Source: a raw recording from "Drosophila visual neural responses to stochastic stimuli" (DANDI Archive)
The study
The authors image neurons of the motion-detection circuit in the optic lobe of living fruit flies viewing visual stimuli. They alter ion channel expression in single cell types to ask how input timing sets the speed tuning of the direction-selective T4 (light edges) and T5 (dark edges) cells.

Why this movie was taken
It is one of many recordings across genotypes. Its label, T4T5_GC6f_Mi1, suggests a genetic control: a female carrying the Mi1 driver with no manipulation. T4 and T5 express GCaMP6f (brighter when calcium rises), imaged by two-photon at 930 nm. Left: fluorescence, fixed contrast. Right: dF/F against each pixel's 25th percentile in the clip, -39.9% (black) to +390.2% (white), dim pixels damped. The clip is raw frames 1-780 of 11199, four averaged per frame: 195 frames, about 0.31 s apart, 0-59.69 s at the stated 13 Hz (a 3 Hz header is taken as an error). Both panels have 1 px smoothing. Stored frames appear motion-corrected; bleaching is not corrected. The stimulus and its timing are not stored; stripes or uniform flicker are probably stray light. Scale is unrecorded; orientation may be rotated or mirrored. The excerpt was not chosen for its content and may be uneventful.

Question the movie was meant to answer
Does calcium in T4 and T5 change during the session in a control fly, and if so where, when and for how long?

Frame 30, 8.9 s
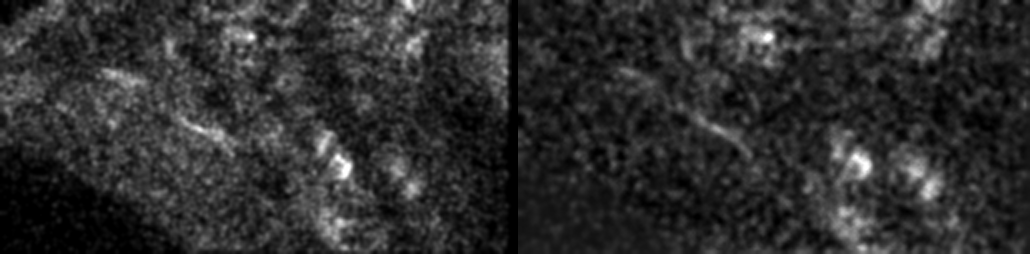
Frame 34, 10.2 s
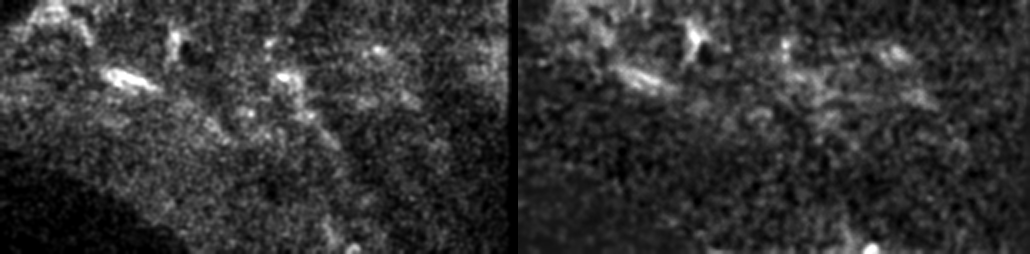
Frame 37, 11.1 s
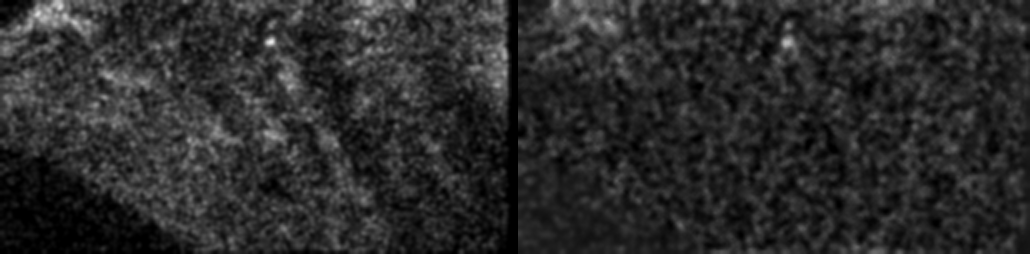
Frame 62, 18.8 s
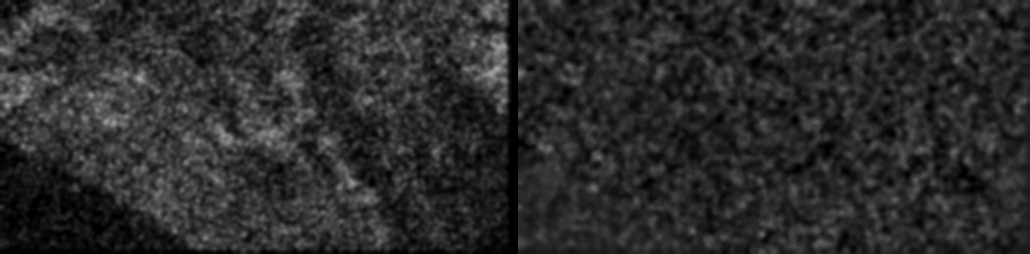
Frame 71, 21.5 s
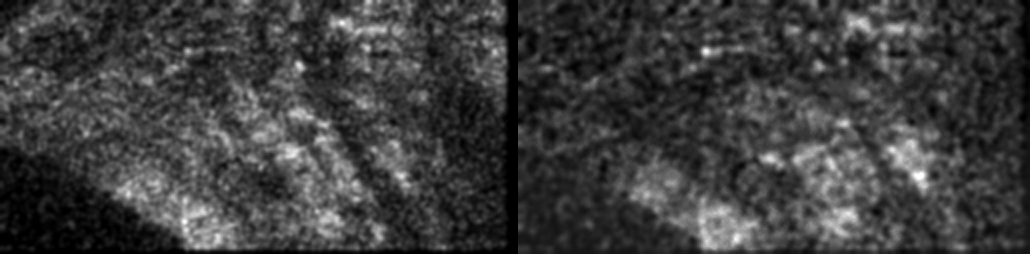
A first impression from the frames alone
Opposite sweep directions seem to use different strips, with light and dark edges sharing the strip beyond the band. Seen: at matching depths beyond the band, the first, second and fifth bouts (8.9, 21.5, 57.5 s) light groups close to the band. The third and fourth bouts (37.2-37.5, 49.2-49.5 s) light groups clearly farther from it. On the other side of the band the strongest late groups also sit farther out at 37.5 and 49.5 s than at 8.9 s, but this is less clean because weaker beads near the band also light at 37.2 s. Inference: direction, not polarity, chooses the strip, as expected where T4 and T5 axons with the same preferred direction converge in a lobula plate layer. Established: the four layers run front-to-back, back-to-front, up, down. An inner pair for one direction and an outer pair for its opposite would fit layers 2+3 against 1+4 under an oblique edge, so the band could be the middle of the stack. The layer assignment is speculative. The notes treated the band's flanks as two parallel strips and did not separate them by direction.

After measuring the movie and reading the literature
Opposite motion directions light neighbouring lobula plate strips
In the deep, far part of this fly's motion-detecting tissue, activity sweeping one way lit one strip and activity sweeping the opposite way mostly lit the strip beside it, whichever edge polarity was involved, as the known layered map of motion direction predicts.

The lobula plate receives T4 (light-edge) and T5 (dark-edge) terminals, sorted by preferred direction into four stacked layers (established; PMC5582866). The first reader proposed that opposite sweeps light different strips beside a dim oblique band, while the two polarities share them.

Limits first. No stimulus record, repeated averages or layer marker exist for this clip, so edge direction is inferred from sweep order and most conditions have one event. Bout 3 lights both far strips: 3 of its 7 active frames favour the inner one, and its time-mean is outer in only 6 of 10 depth rows. In the shallow half the split is absent. The claim is therefore local to the deep far side.

There, 5 of 5 bouts favour the expected strip by peak, four of them cleanly. Bouts 1, 2 and 5 are inner in 10 of 10 depth rows each, bouts 3 and 4 outer in 9 of 10. The two strips lie about 35 px apart; drift never exceeds 1.6 px, and single frames show the same ordering, so neither drift nor projection made it.

The groups differ in sweep. Bouts 1, 2 and 5 run deep to shallow in three strips; bouts 3 and 4 run shallow to deep in the two near-side strips, but the far strips show this clearly only for bout 3. Two input-side structures separate polarity: one favours bouts 1, 3 and 5, the other answers only 2 and 4. The direction map from one polarity predicts the other's on the far side (r=0.69-0.74, at the top of the shifted-map range). Polarity has a secondary effect as well.

The near flank is not a second clean example. Its cross-polarity match ranges from not significant to significant by method, and its strips change preference with depth. That defeats the pairing of inner strips with layers 2+3 and outer with 1+4. Curved strips, neurites, or position-dependent tuning (PMC8769539) could contribute.

Of four other movies, one control fly repeats the rule clearly: opposite sweeps occupy separate strips at 12 of 12 upper depth rows for both polarities, though 4 of 7 deeper. A Mi4 control agrees in part, one movie is unclear and one too mobile.

The best reading, about 85% for the deep far strips, is the textbook directional layering seen through ordinary moving edges. The strip switch is seen; layers, directions and light or dark identity are inferred; cause is untested. The source paper could not be read. Because the rule is in print and used routinely to pick terminals (PMC13211874), nothing in the main claim is new and interest is low.

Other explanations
(1) Same layer, with the offset following edge position: about 7%. Against: the offset holds across 100 px of depth here and 120 px in rec_15983250. For: in the shallow half both directions light the same strips. (2) Drift: under 1%; maximum 1.6 px against about 35 px. (3) Polarity alone chooses the strip: about 2%; each far strip takes both polarities in 2 of 2 movies with a usable set, though polarity has a secondary effect here. (4) The bouts differ in axis (oblique edges) rather than being exact opposites: about 25%, compatible with the main reading; only the in-plane sweep is measured and there is no stimulus record. (5) Some near-side signal is neurites or another neuropil: about 40% for that flank.

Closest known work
Nearest opened: PMC5582866, which states, citing Maisak et al. 2013, that T4 and T5 of each direction project to one of four lobula plate layers (front-to-back, back-to-front, up, down). Same rule; there stated with known stimuli, here inferred from sweep order. Nothing in the main claim is left as new. Maisak 2013 itself was not opened. 
PMC8769539 (opened): GCaMP6f in T4/T5 terminals, ON and OFF edges; tuning in layers A/B varies with dorsoventral position, C/D are unimodal. A lead for the mixed near flank, but its variation is mainly across planes and is not a reversal within one plane. 
PMC13211874 (opened): uses ON and OFF edges in four directions and assigns pixels to layers A-D by position. Same logic, used as a method. 
PMC5047565 (opened): T4/T5 terminals light specific sublayers for each cardinal direction; gratings, so no polarity comparison.

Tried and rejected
Tests the claim needs. Run: fixed-depth row counts, peak against time-mean projection, single-frame check, whole-clip drift, sweep slopes in both flies, cross-polarity prediction with and without row means. Not possible: stimulus records, full-recording averages, layer marker. 
Projection: peak maps could exaggerate a strip by joining different frames. Time-means keep the split in 4 of 5 bouts and weaken bout 3 (6 of 10 rows); in the frame with most deep far-side activity, inner exceeds outer in bouts 1, 2, 5 (45 against 4, 52 against 14, 39 against 4) and outer exceeds inner in bouts 3, 4 (44 against 28, 41 against 12). Projection is therefore not the cause. Four-frame averaging and the 25th-percentile baseline cannot shift a strip by 35 px; excerpting limits the clip to one event per condition, mostly. 
Rejected: whole-depth split; 2+3 against 1+4 pairing; matching the opening frames to bout 4 (r 0.20); drift. The shifted-map null is strict because strips are periodic; the far-side result sits at its upper end (99.6th percentile or above), not always beyond its maximum.

